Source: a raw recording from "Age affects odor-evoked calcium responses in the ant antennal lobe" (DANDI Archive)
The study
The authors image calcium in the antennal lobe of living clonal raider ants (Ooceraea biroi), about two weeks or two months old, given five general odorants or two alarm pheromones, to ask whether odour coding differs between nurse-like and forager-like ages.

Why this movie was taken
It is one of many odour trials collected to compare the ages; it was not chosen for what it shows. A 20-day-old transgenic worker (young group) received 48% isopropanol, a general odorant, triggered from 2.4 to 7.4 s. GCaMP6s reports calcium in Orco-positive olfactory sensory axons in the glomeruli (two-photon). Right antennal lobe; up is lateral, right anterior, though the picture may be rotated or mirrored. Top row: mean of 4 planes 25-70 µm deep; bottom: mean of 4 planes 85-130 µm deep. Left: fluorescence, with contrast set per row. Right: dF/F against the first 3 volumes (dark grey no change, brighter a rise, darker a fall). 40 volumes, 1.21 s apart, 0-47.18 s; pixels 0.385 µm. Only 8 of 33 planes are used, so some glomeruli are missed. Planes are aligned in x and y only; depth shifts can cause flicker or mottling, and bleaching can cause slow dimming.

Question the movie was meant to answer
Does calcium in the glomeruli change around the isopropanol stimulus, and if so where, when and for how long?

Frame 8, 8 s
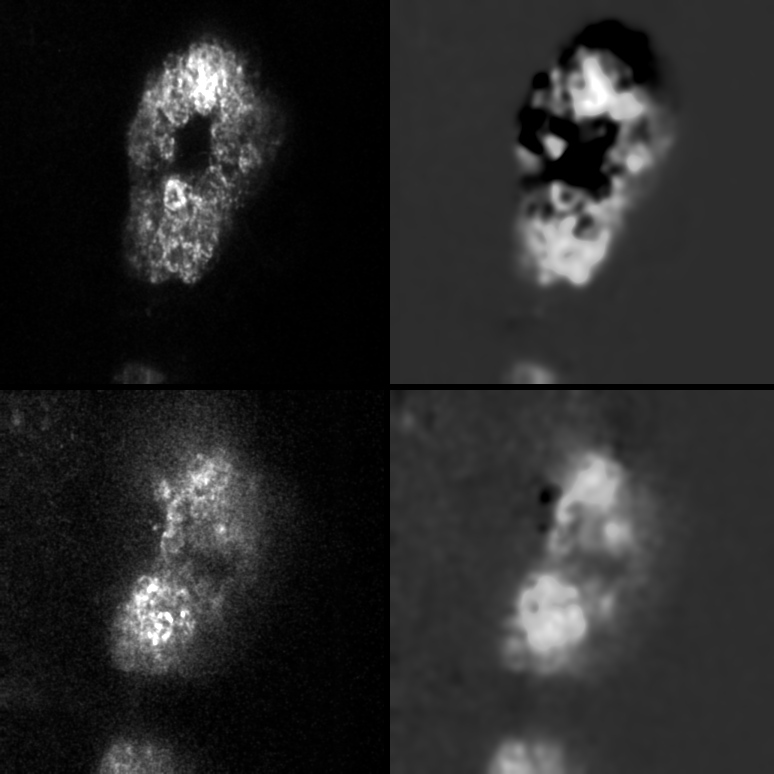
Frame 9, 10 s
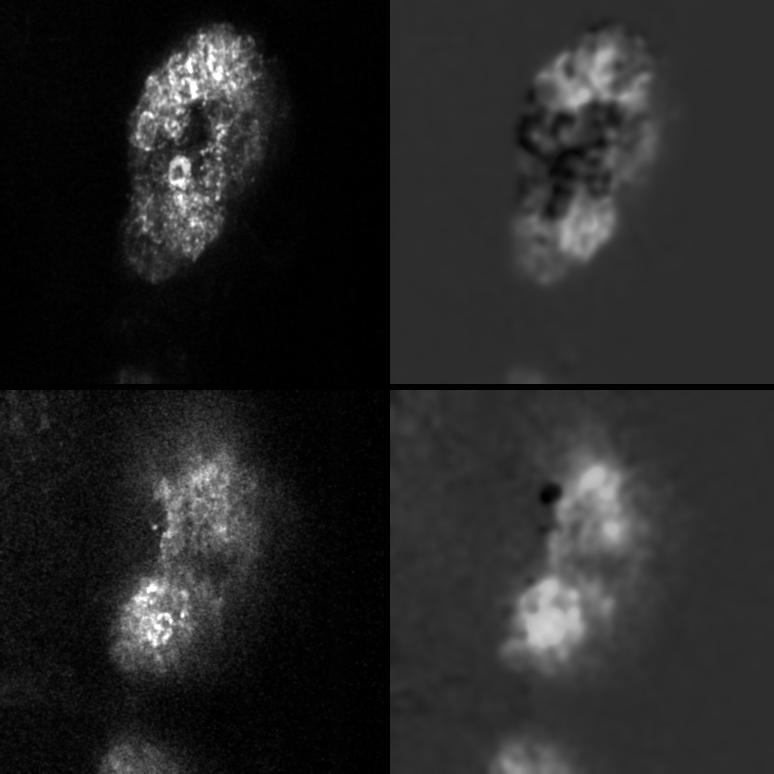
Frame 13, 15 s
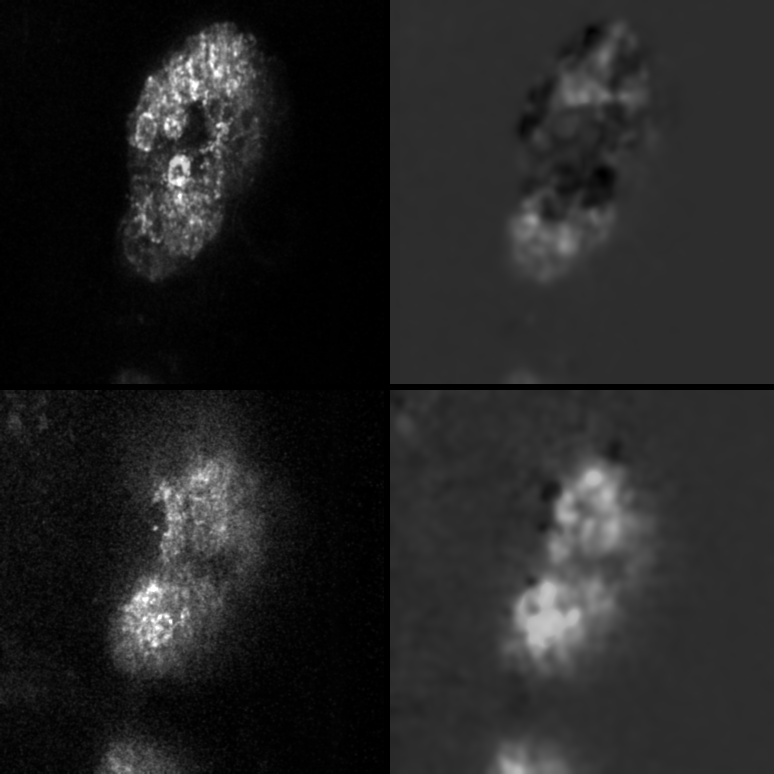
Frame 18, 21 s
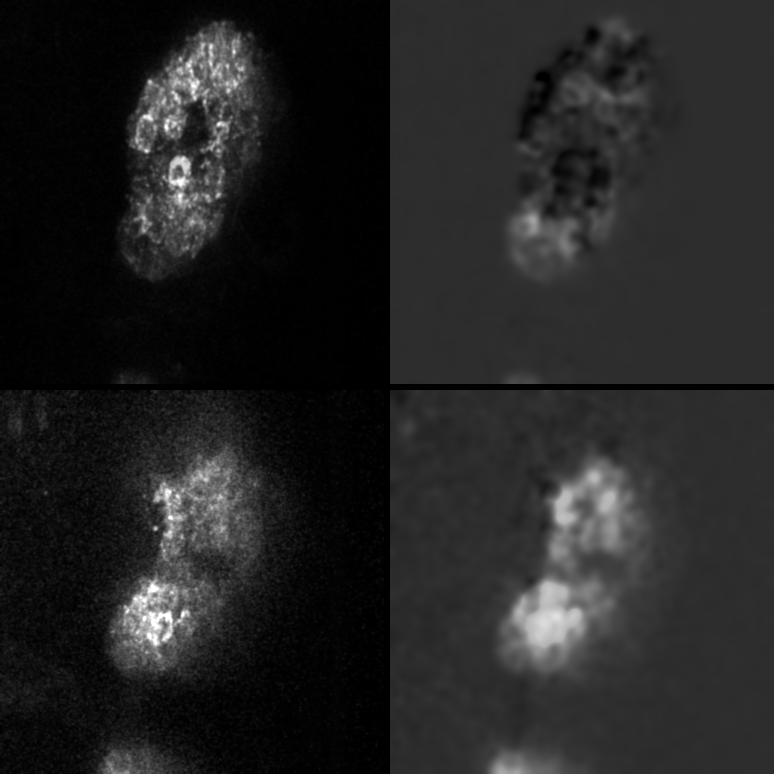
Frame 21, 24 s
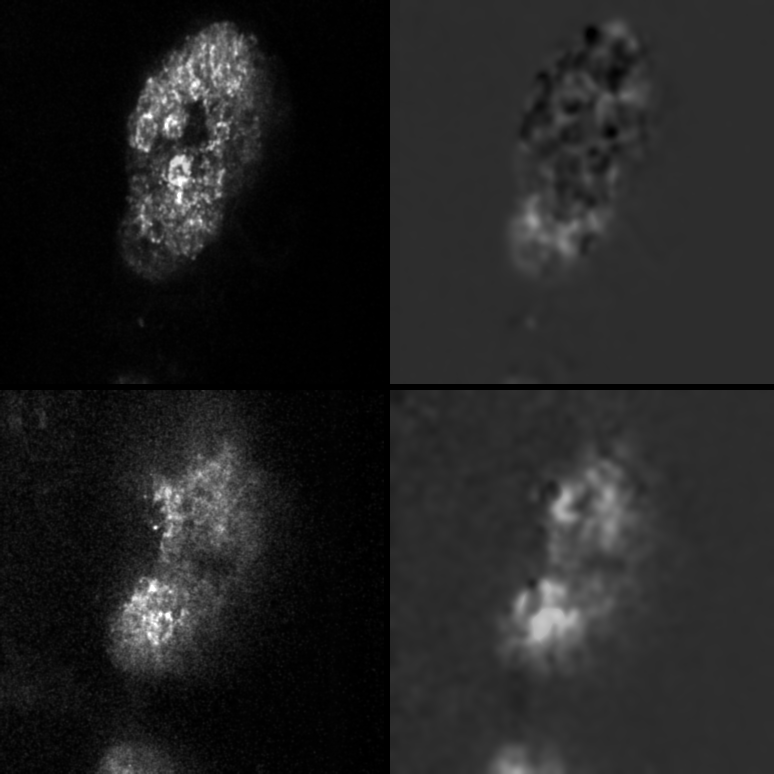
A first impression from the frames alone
Sensory-axon calcium in the deep medial cluster far outlasts the odour trigger. The cluster stays roughly 60-90% above baseline from 8 to 22 s and above half its greatest rise until about 29 s, while most shallow glomeruli fade much earlier (frames, with values from the notes). GCaMP6s decay normally takes seconds at most (established knowledge), so the receptors are probably still being driven, or the terminals clear calcium slowly (inference). The same slow decay in another isopropanol trial without displacement argues against a lasting depth offset. Because this is the lobe's input, the persistence would start before the local circuit, although presynaptic modulation could shape it.

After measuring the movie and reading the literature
Ant smell signals outlast the odour pulse
After a five-second puff of concentrated isopropanol, calcium in the smell-nerve endings of three young ants took roughly 12 to 26 more seconds to fall by half in the deep part of the smell centre, but whether the nerves keep firing, clear calcium slowly or still meet lingering odour cannot be told from these movies.

No test of the cause was possible: these files hold no odour measurement, spike recording or calcium-independent label. What follows is a confirmed time course with an open explanation.

Receptor neurons bring odour information into the antennal lobe, and the indicator sits in their axons. After isopropanol, commanded from 2.4 to 7.4 s, the deep medial glomeruli of the main movie stay 67-96% above baseline from 8.5 to 22 s and halve at 27.8 s. Their rings are brighter and sharp. The same area halves at 20.6, 33.9 and 21.8 s in the three other isopropanol trials: 4 of 4 trials, but 3 ants. Propionic acid in the same ant gives no deep rise.

The brain jumps in frames 6-8 of the main movie. Fine structure recovers to about 0.9 in shallow planes but only 0.7 in the deep cluster, and the hump at 19 s is missing from the same-ant repeat. The trials without that jump make displacement an unlikely main cause.

The finding should be narrowed. Persistence is not confined to the medial cluster: deep lateral areas share it. Shallow medial glomeruli also last in the main movie once motion frames are left out, while shallow lateral ones halve at 13.3 s. Ten seconds after the command, 127/191 to 190/206 deep tiles are above half their peak, against 20/106 to 47/85 shallow ones.

What keeps calcium up? A rise or plateau 3-7 s after the command, beyond 1-2 s of lag, suggests continuing drive. Lingering isopropanol is the simplest source, but its simplest form fails a test: saturated, sensitive areas should rise first and fall last, yet late-falling areas rise later in 4 of 4 trials (rho 0.30 to 0.62), with no such relation within the deep planes of two. Slow receptors, slow calcium clearance, or lingering odour with different adaptation fit this better. Averaging four planes could mix fast and slow signals and contribute to that correlation, though it could not create the late signal.

The source paper reports broad isopropanol responses in young ants, by its caption plots time courses for focal glomeruli, and takes its 'peak' from frames 9-14, already after the command. I found no discussion of this persistence. The nearest work opened, PMC5960692, shows prolonged calcium in fly receptor axons with checked pulses. What remains new is the ant, the dose and the breadth. The practical lesson is not to equate valve time with odour time; a photoionisation detector and sensillum recordings would decide the cause.

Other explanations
1. Receptor neurons that switch on and off slowly and keep firing in clean air, about 30%. FOR: slow-rising areas are also slow-falling in 4 of 4 trials; known in fly receptor neurons. AGAINST: no spike record; it spans most of the deep lobe; no relation within deep planes in 2 of 4 trials.
2. Slow calcium clearance or indicator buffering or saturation in terminals without continued firing, about 20%. FOR: it too gives slow rise with slow fall; removing an assumed 8 s decay leaves only about 13-22% of peak drive at 12-14 s in 16036870. AGAINST: fast areas with the same indicator halve at 11-14 s; the late peak of 16039708 still needs drive.
3. Lasting depth offset after the frame 6-8 jump as the main cause, under 3%. AGAINST: 3 of 3 other isopropanol trials show the course without that jump. It may have made the hump at 19 s in the main movie.
4. Trigger, laser or display artefact, about 1%. AGAINST: absent with propionic acid in the same ant, 1 of 1.
5. Averaging: each deep panel is a mean of 4 planes spread over 45 um, and scattered light mixes glomeruli. It cannot create a late rise, but it can make the lobe look uniform, link rise and fall times by mixing fast with slow signals, and hide fast glomeruli.

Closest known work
NEAREST: PMC5960692 (opened). Fly receptor-neuron axons show 'on', 'off' and 'prolonged' calcium (median 27% prolonged) with sensor-checked pulses and suction. Same: axon calcium outlasts the odour, differently by glomerulus. Differs: fly, other odours, dilute; most positive responses fall quickly. Left as new: only the ant, isopropanol at 48%, and breadth over the deep lobe, without an odour measurement.
PMC4994068 (opened): strong odour gives seconds of post-pulse activity in fly receptor neurons, sharpened in terminals but partly left at the highest dose. Differs: voltage, 1 s pulses, odour measured.
PMC4735300 (opened): some odorants keep fly Or42b neurons firing for minutes after 0.5 s. Differs: one receptor, spikes.
PMC9925048 (opened): locust receptor neurons have four response motifs including a delayed one. Differs: spikes.
PMC11265976 (source, opened): breadth reported, persistence not discussed.
Hart et al. 2023 on the same ant line, tried under an id recalled from memory (PMC10334690), was not in the open collection and is unchecked.

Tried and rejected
- Saturated sensitive neurons in a draining odour as the whole answer: weakened by the rise-fall test, which I ran on review; my earlier 60% for lingering odour was lowered to 45%.
- Depth shift as sole cause: rejected (3 of 3 trials without the jump).
- First tile map: shallow main tiles were dominated by motion frame 8 (most at 9.7 s) and were replaced by a check, which interpolates across frames 6-8. Main-movie rise times therefore depend on interpolation.
- A check p values are not used, because tiles are not independent; 24-pixel tiles give the same signs across all tiles.
- Exponential fits gave unconstrained time constants of 10-79 s; half-times used instead.
- The fast-tenth curve in 16045219 is unusable because of dim-pixel normalisation. A hand-picked deep spot there stays near 0.4-1.2 until about 28 s: one place, with later motion.
- The patch at the lower edge also jumps with motion in the propionic acid movie, so it is weak evidence.
- Not testable here: odour time course, solvent, lower dose, older ants, calcium-independent label.
- Searches: checks.

